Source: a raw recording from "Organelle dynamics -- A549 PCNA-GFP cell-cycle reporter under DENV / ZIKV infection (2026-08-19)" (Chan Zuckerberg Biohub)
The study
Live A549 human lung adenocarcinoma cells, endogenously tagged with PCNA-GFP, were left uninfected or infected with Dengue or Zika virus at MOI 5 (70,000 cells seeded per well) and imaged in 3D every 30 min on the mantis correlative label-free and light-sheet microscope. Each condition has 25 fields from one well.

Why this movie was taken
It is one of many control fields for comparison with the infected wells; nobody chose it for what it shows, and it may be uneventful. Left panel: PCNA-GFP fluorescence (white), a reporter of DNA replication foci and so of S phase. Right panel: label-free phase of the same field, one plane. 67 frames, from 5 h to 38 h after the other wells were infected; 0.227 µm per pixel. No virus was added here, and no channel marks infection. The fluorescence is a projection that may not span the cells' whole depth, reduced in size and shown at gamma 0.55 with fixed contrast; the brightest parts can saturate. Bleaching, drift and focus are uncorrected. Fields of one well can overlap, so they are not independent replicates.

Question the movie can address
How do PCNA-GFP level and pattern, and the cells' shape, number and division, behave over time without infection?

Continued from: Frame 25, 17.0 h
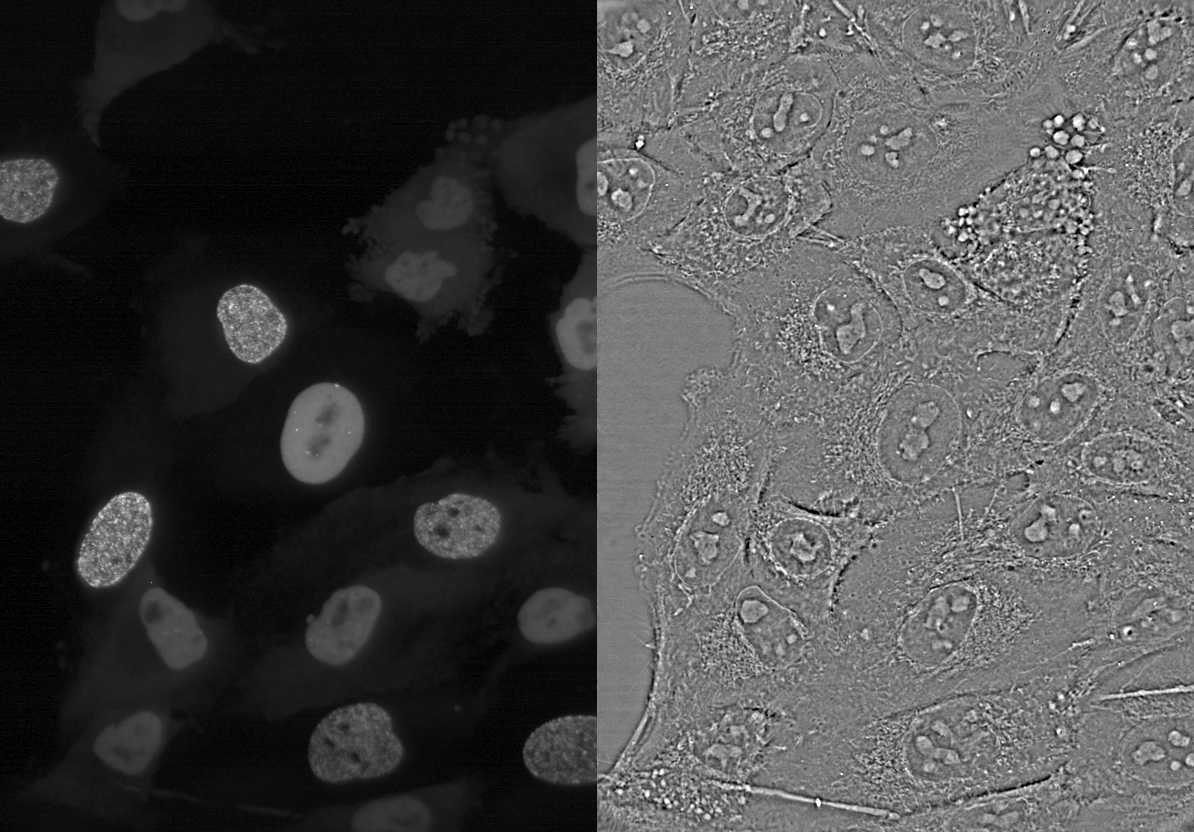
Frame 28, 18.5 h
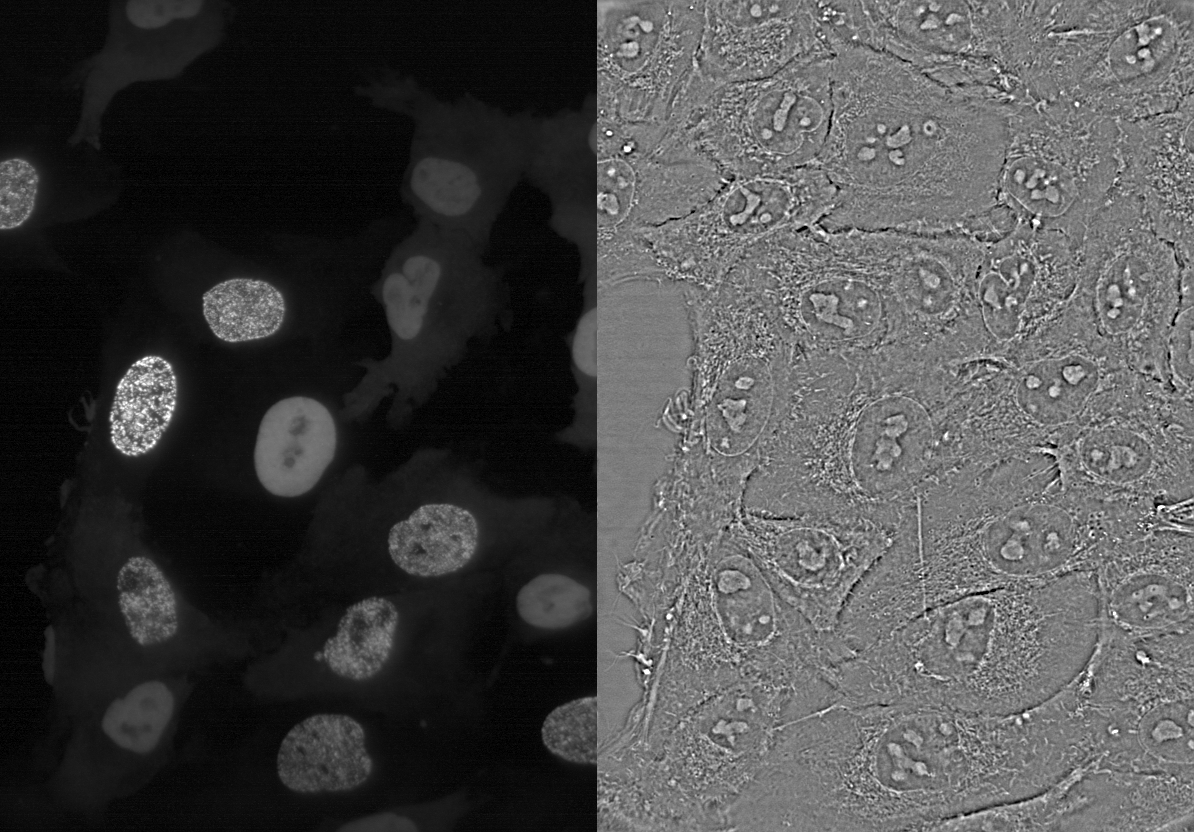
The two daughters of the first mitotic cell enter S phase almost together. The specks seen at 17.0 h become fine foci across both nuclei by 17.5 h and stronger ones by 18.0 h, while PCNA still spares the nucleoli. That confirms the tentative call and puts G1 at roughly 4.5 to 5 h after cytokinesis. Such matched timing suits sisters that inherited similar CDK activity and licensing state, and supports their assigned lineage. The small bud stays beside one nucleus; whether its DNA replicates is unclear.

The central oval nucleus loses its last specks by 18.5 h and is uniformly smooth outside its nucleoli, so it is now in G2. The elongated gap-side cell's foci brighten and coarsen, with darker nucleoplasm between them, suggesting mid S heading toward late.

The lobed cell's daughters lose most blebs by 18.0 h, spread fringed margins between neighbours and concentrate PCNA in smooth, focus-free G1 nuclei. One nucleus remains cleft. The lower cell's intercellular thread is no longer evident by 18.0 h, possibly through abscission.

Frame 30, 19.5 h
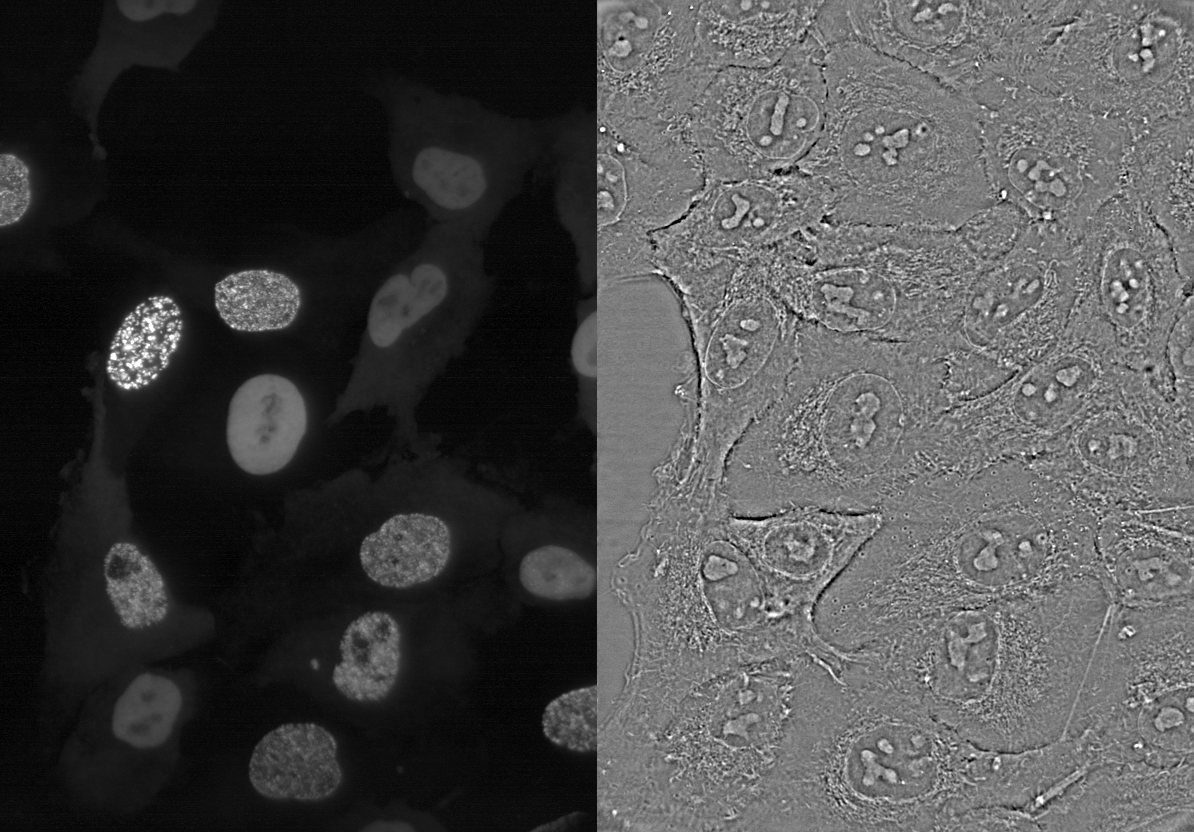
The gap-side elongated cell moves into late S: its PCNA resolves from crowded foci into larger, separated bright clusters, and the nucleoplasm between them darkens. This probably reflects PCNA concentrating on clustered late-replicating chromatin. It is the cell that entered S by 6.0 h, so its S phase has already lasted about 13.5 h, well beyond the mean of 7.6 to 10.1 h in three other human cell types [PMC6423720]. Its upper neighbour keeps dense, finer foci and is at an earlier stage, although it too has been replicating since 9.0 h.

The sisters of the first mitotic cell remain in early-type S. The small PCNA-containing body of one sister, present since soon after its birth, now lies clearly apart from the nucleus. That favours a micronucleus formed at the last mitosis over a bleb, though a fine connection could be unseen.

The central oval nucleus stays smooth, consistent with G2. The lobed cell's daughter elongates and draws in its fringed margin while its nucleus stays focus-free. A small cell without visible PCNA-GFP also contracts into retraction fibres, but its intact nucleus and nucleolus give no sign of mitosis yet.

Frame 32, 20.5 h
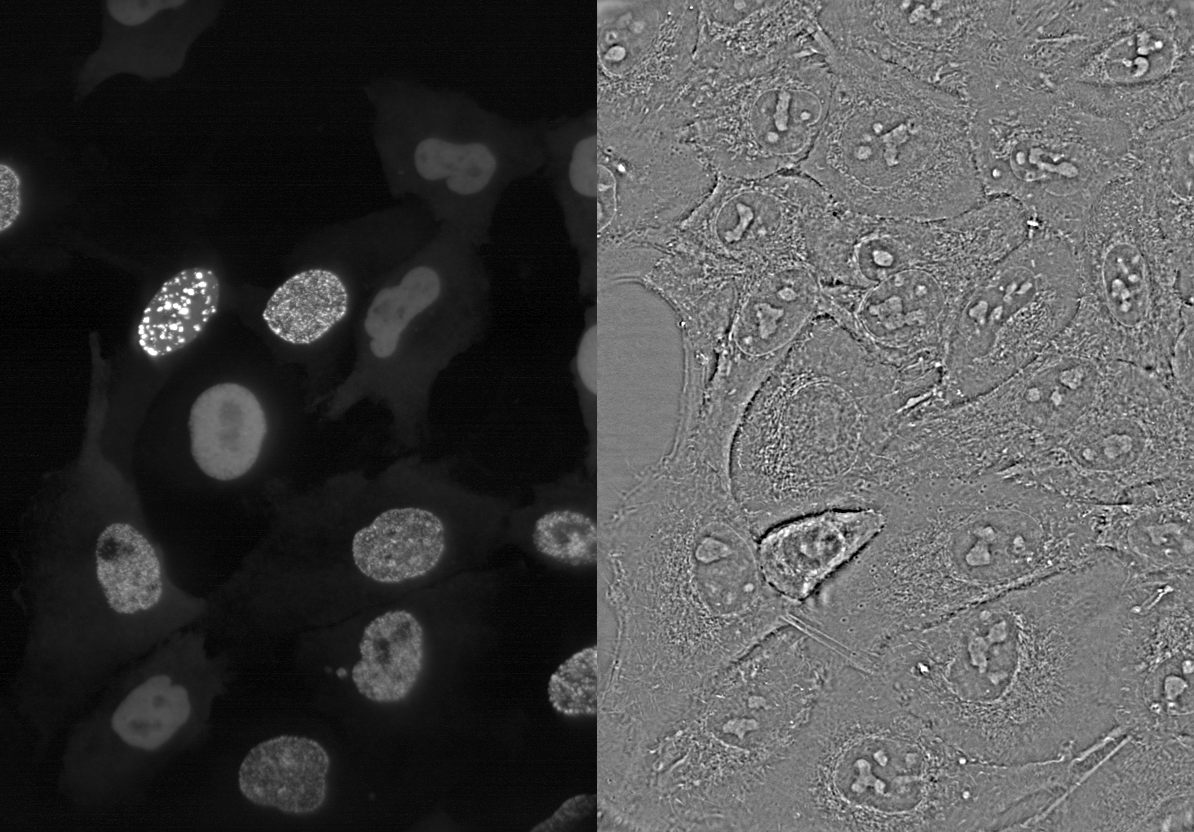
The central oval cell is probably entering prophase. By 20.5 h its nucleoli have faded in phase, the dark nucleolar spaces in its PCNA have blurred, and its margin has drawn in toward the nucleus. In other cells CDK1 activation halts ribosomal transcription and disassembles nucleoli at this stage. PCNA remains nuclear, so the envelope probably still holds, about 2 h after the last replication specks disappeared.

The elongated gap-side cell advances through late S: PCNA resolves into fewer, larger, well-separated foci. Its upper neighbour keeps dense foci. A nucleus at the side away from the gap, smooth at 19.5 h, has clear foci by 20.0 h. It belongs to the edge-cell daughter born at 10.5 h, so its G1 lasted about 9.5 h, nearly twice that of the first mitotic cell's daughters.

The lobed cell's daughters stay focus-free, but the upper one's nucleus becomes deeply two-lobed, so irregular nuclear shape now affects both. Two small PCNA-containing bodies now lie beside the first mitotic cell's daughter nucleus; fragmentation or a previously hidden second body could explain this. The small PCNA-negative cell contracts further, trailing retraction fibres, with nuclear structure still visible.

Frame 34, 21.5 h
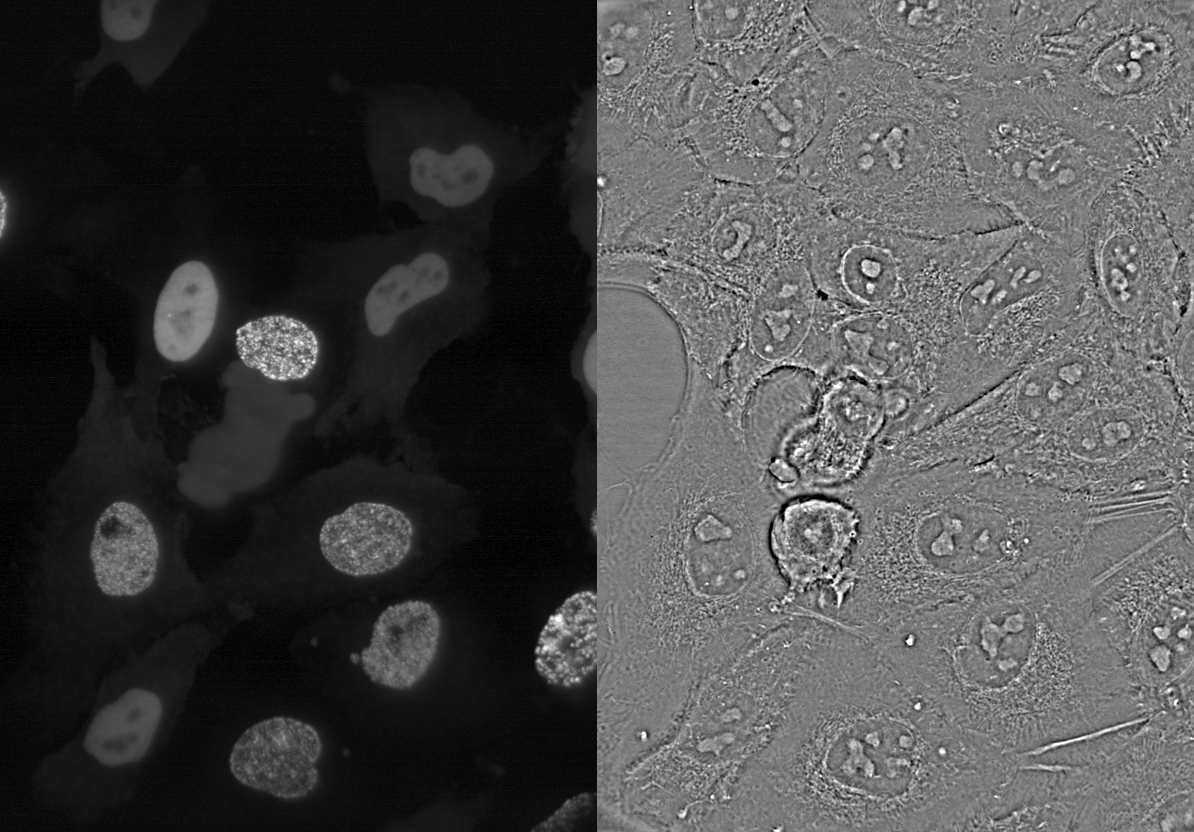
The central oval cell carries the suspected prophase through into division. By 21.0 h it is a sphere on retraction fibres with PCNA evenly diluted through it, so the envelope broke down within about 2.5 h of its last replication specks. At 21.5 h it is elongated, indented and blebbing at its ends, which fits anaphase or early cytokinesis, though two daughters are not yet separate.

The elongated gap-side cell finishes replication abruptly: its bright late foci are reduced to a few specks within 30 min, and the nucleoplasm brightens as PCNA is released. It is now approaching G2 after roughly 15 h of S phase, if its identity has been followed correctly. Its upper neighbour's foci brighten and coarsen, suggesting progress toward mid S.

The two PCNA-containing bodies persist beside the sister nucleus. The lobed cell's daughters remain focus-free, consistent with G1. The small PCNA-negative cell rounds up, but a nucleolus-like body remains, so mitotic entry and stress-related contraction are both still possible.

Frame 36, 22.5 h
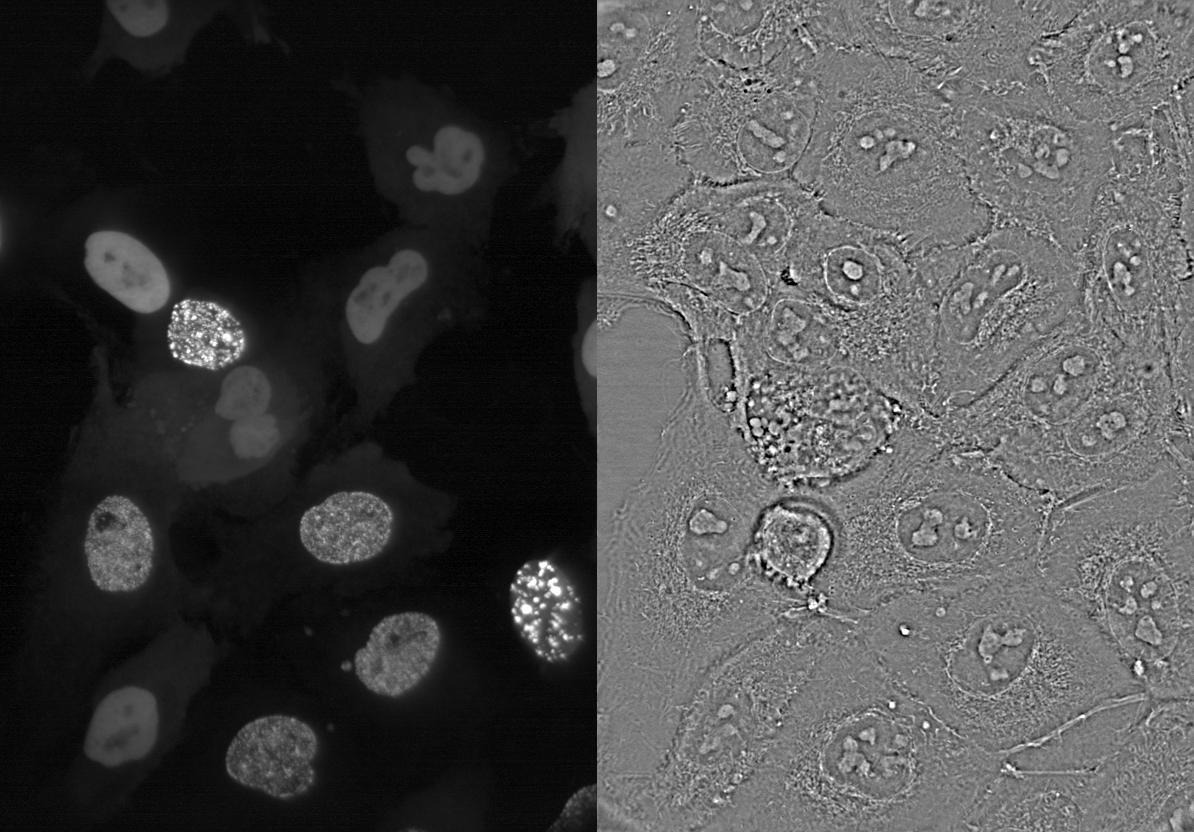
The central oval cell finishes segregating its chromosomes and rebuilds two nuclei. By 22.0 h two separate bodies each concentrate faint PCNA in a nucleus, showing that envelopes have re-formed and import has resumed. By 22.5 h the nuclei abut within a spreading, vesicle-rich area. The surrounding cytoplasm differs in PCNA intensity, favouring overlapping sisters, but no boundary is clear between the nuclei, so furrow regression into one binucleate cell cannot be excluded.

The elongated gap-side cell loses its last replication specks, consistent with G2, and its nucleus shifts toward the gap with its neighbour's. That neighbour coarsens PCNA into bright clusters over darker nucleoplasm, approaching late S. A nucleus now at the far side is already there, with a few very large foci; it is the former bottom nucleus that entered S by 7.0 h, so it has been replicating for about 15.5 h.

The lobed cell's daughters remain focus-free about 5.5 h after division, and the upper nucleus becomes more deeply lobed. The PCNA-negative cell stays rounded, still with a nucleolus, and does not divide; a slow approach to mitosis and a stress-related contraction both fit.

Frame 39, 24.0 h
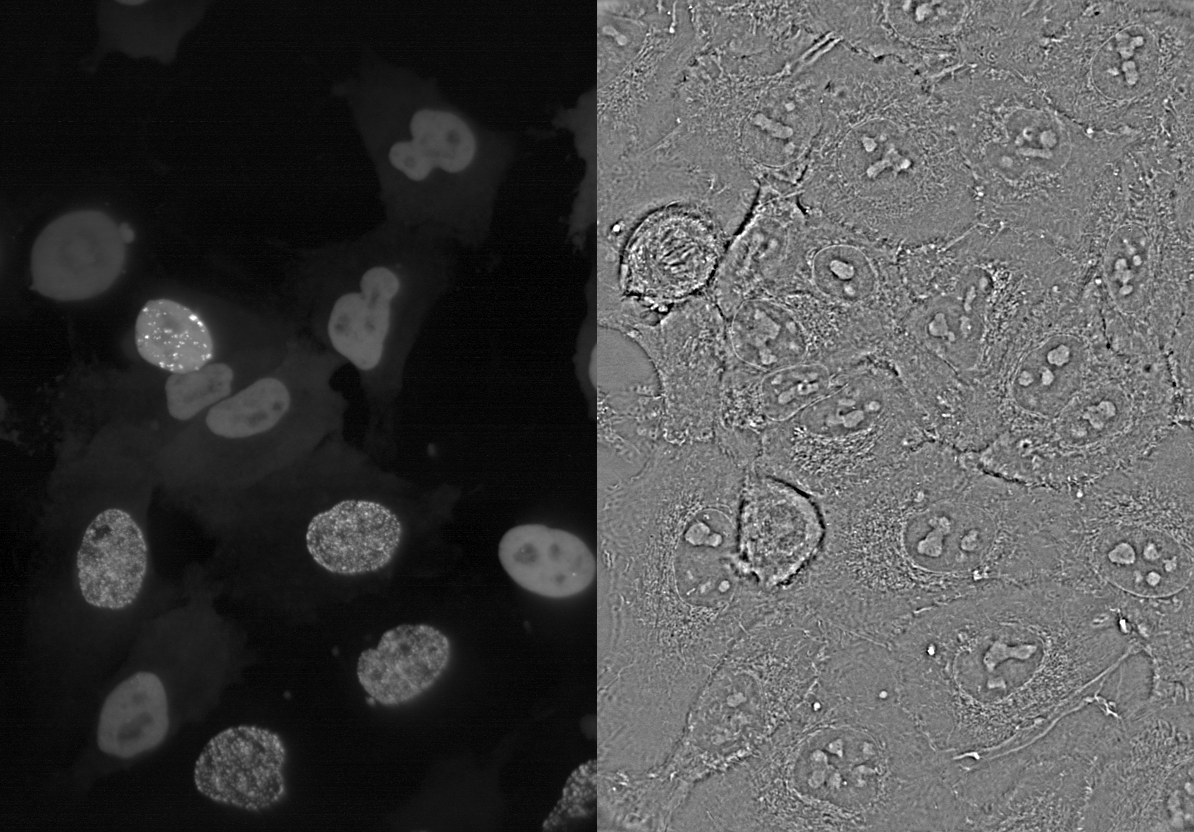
The elongated gap-side cell takes a short G2 straight into mitosis. Its nucleus indents by 23.5 h as its nucleoli fade in phase, and by 24.0 h the cell is a sphere with PCNA throughout, so the envelope broke down about 1.5 to 2 h after its last replication specks. A slightly distinct centre probably holds condensed chromosomes.

Two neighbours finish S phase by the same abrupt release. The far-side nucleus drops from very large foci to specks by 23.0 h and is smooth by 24.0 h, ending an S phase of about 16 h that began by 7.0 h. The upper neighbour's bright clusters dissolve between 23.5 and 24.0 h, about 15 h after its foci first appeared. S phase is therefore long and rather uniform in this field.

The central cell's two daughter nuclei enlarge and regain nucleoli, without foci, as in early G1, and a line now runs between them in phase, favouring two cells over one binucleate cell. The PCNA-negative cell broadens without dividing. The lobed cell's daughters stay focus-free about 7 h after division, already a longer G1 than the first sisters'.

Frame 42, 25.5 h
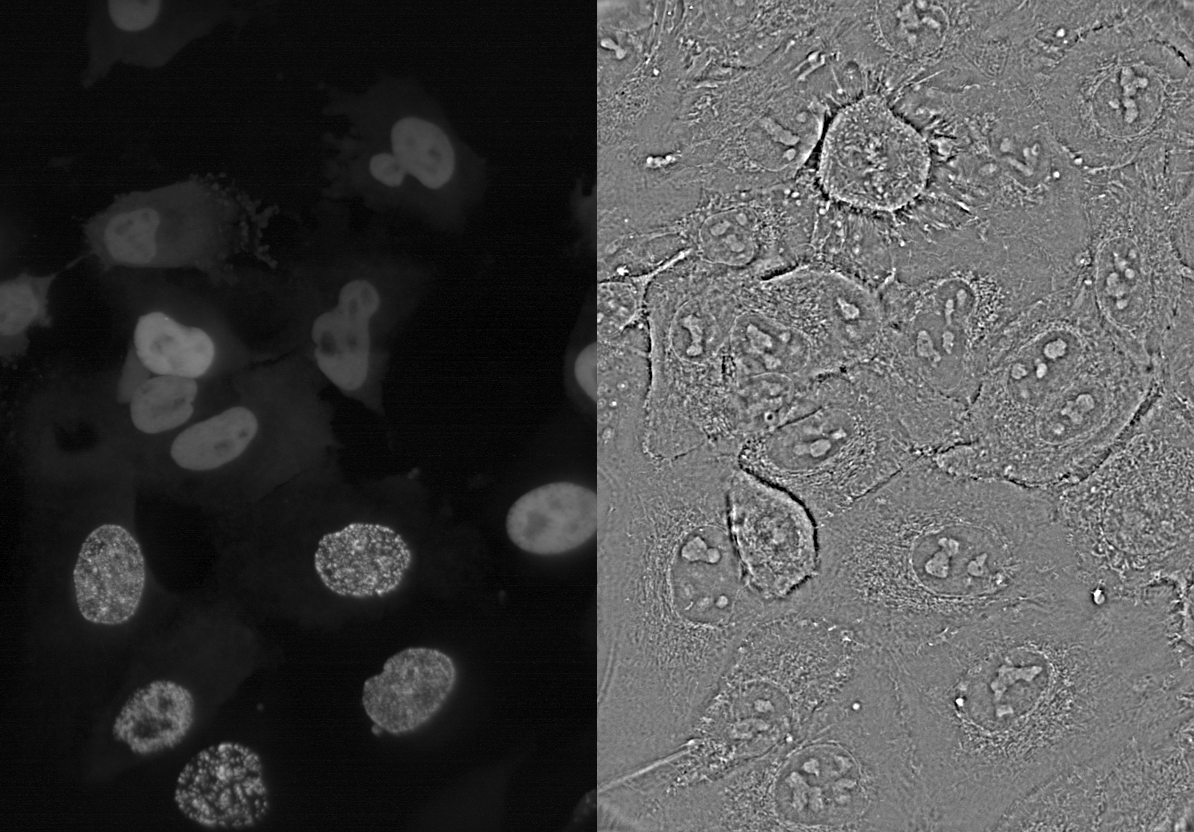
The elongated gap-side cell completes mitosis: by 24.5 h it is two blebbing daughters, and by 25.0 h PCNA is returning to faint nuclei. The inner daughter has spread and regained nucleoli by 25.5 h. Its upper neighbour's remaining specks fade, consistent with G2.

The far-side cell is probably in prophase: by 25.5 h its nucleoli have faded, the dark spaces in its PCNA have blurred and its margin is retracting, while PCNA remains nuclear. A large upper cell without visible PCNA-GFP loses its nucleoli by 25.0 h and rounds onto retraction fibres by 25.5 h, indicating mitotic entry. The small contracted PCNA-negative cell elongates without rounding fully.

A lower nucleus, smooth at 24.0 h, has strong foci by 24.5 h, marking S entry. It is a daughter of the lower cell that divided at 14.5 h, so its G1 lasted about 10 h, close to the edge-cell daughter's 9.5 h; the first sisters' 5 h now looks unusually short. The lobed cell's daughters remain focus-free about 8.5 h after division; one upper lobe now looks nearly separate, though a connecting strand could be hidden.

